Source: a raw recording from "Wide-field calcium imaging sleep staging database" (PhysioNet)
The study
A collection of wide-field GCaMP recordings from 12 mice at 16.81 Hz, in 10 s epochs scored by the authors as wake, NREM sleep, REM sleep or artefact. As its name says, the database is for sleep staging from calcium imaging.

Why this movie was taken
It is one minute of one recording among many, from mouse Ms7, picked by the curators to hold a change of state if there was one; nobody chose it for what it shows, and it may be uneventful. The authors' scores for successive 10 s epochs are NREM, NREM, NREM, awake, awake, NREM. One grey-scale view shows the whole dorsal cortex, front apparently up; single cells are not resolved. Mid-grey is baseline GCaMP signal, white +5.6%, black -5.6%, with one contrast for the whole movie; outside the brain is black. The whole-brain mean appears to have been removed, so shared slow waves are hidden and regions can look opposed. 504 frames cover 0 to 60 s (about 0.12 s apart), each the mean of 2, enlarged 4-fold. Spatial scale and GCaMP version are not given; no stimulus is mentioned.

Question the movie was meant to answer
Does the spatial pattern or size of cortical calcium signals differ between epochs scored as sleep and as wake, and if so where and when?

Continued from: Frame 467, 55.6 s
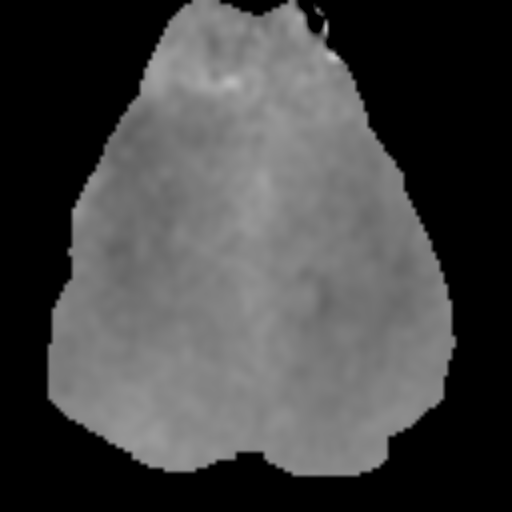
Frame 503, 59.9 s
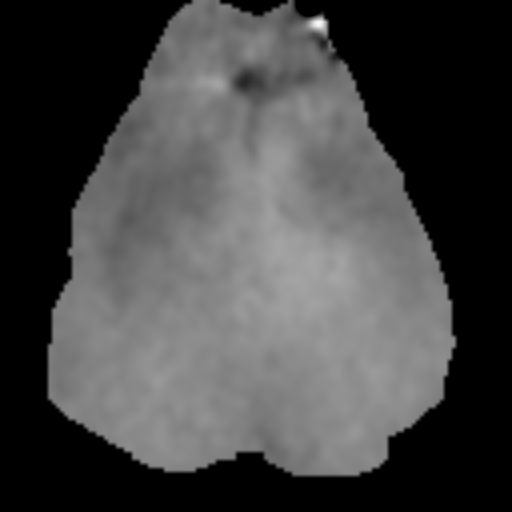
The hemispheres trade dominance again before sinking together, in the final scored-NREM epoch, and the focal posterior site drops once more. At 56.3 s motor to parietal cortex is low in one hemisphere up to the midline, while motor cortex across it stands high. This fades by 57.7 s. At 58.1 s the parietal site falls about 2% within a quarter of a second, 3.2 s after its last drop, and half recovers in an eighth of a second. As it recovers, the cortex lateral to it sinks to about 1.5% below average until 58.6 s, so here the drop leads a broader low on its own side, possibly by recruiting coupled neurons. The site then ends relatively high, so its neurons are not persistently silenced.

By 59.9 s motor and somatosensory cortex is low on both sides, deeper on one, with medial parietal cortex relatively high. Coupled but partly independent populations falling quiet in turn could produce this.

Between 59.2 and 59.9 s the frontal midline spot, one arm and the anterior sinus darken, and the probable olfactory bulb dims slightly. Central cortex as a whole is a little above average, so a small hidden rise may contribute, but the uneven arms still call for local blood or movement.

Across this minute, similar paired and one-sided lows occurred in both scored states; shared slow-wave size remains hidden.

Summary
Cortical populations linked by the corpus callosum and shared thalamic input probably fall quiet and refire together. GCaMP reports the calcium changes, probably mixed here with absorption by blood. In scored NREM (0 to 30 s), lateral, probably somatosensory, cortex repeatedly dipped on both sides. From 9.7 to 14 s a low moved forward in steps to motor cortex, and by 15.1 s medial parietal cortex was low instead. Central cortex sank at 20 to 22 s and rose to a peak near 23.8 s, probably a shared down-state and rebound, with one further surge at 26 to 27 s.

Around the start of scored wake, motor cortex dipped while visual and retrosplenial cortex rose (30.0 to 30.3 s), a contrast gone by 31.7 s. Cortex was nearly flat by 36.0 s, but posterior lows returned from 36.5 s and alternated between hemispheres, as at 43.7 to 47.5 s. One parietal site dropped sharply at 8.0, 41.5, 46.0, 50.5, 54.9 and 58.1 s, in both states. In the final scored NREM, hemispheres traded dominance until paired motor and somatosensory lows appeared at 59.9 s.

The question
This movie answers only partly. No sustained pattern separated the scored states. Regional differences were largest at 20 to 30 s (NREM) and smallest at 30 to 40 s (wake), but grew again at 40 to 50 s, still in wake. Mirror areas were well matched from 10 to 40 s, across both scores, and poorly matched in the last wake and last NREM epochs, with the first NREM epoch between. Signs of a hidden cortex-wide low were as strong at 45 to 46 s in wake as at 20 to 22 s in NREM; only the large rebound at 23 to 27 s was confined to NREM. Shared slow-wave size cannot be compared because the mean was removed. Ten-second scores cannot time the transitions, blood may distort regional size, and one minute from one mouse cannot establish a state effect.

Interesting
1. A parietal or hindlimb somatosensory site dropped 2 to 4% six times, each fall taking an eighth to a quarter of a second and the recovery about as long. Five came after 41 s, 3.2 to 4.5 s apart, across both scored states. It could be a recurring local off-period, or suppression in an excitable or injured patch. In another recording of this mouse, in scored NREM, the same region instead flashed brighter, with a weaker mirror flash, so it may be unusually excitable; here no flash precedes the drops and no mirror area joins. I am moderately confident it is neuronal. Electrodes there, with raw fluorescence and reflectance, would test this.

2. Hemispheres traded dominance, especially at 43 to 56 s, suggesting that interhemispheric coupling loosened. Elsewhere, bilateral correlation is lowest awake and highest in NREM (PMC7758068) and falls further during whisking (PMC8253780), so arousal or movement lasting past the scored wake is a rival to drowsiness. I have low to moderate confidence, since mean removal can create apparent opposition. Unsubtracted bilateral signals with whisker video, across many state changes, would test it.

3. The frontal veins and sinus formed a bright T during cortical lows (18.6, 21 and 44.9 s) and a dark T during the apparent rebound (23.1 s). Tissue in front of the veins, probably olfactory bulb, moved opposite to central cortex even more consistently, here and in three other recordings of this mouse. Both may reveal the removed mean, but one arm often changed alone, so confidence is moderate. Restoring the mean, adding reflectance imaging and tracking movement would separate the causes.

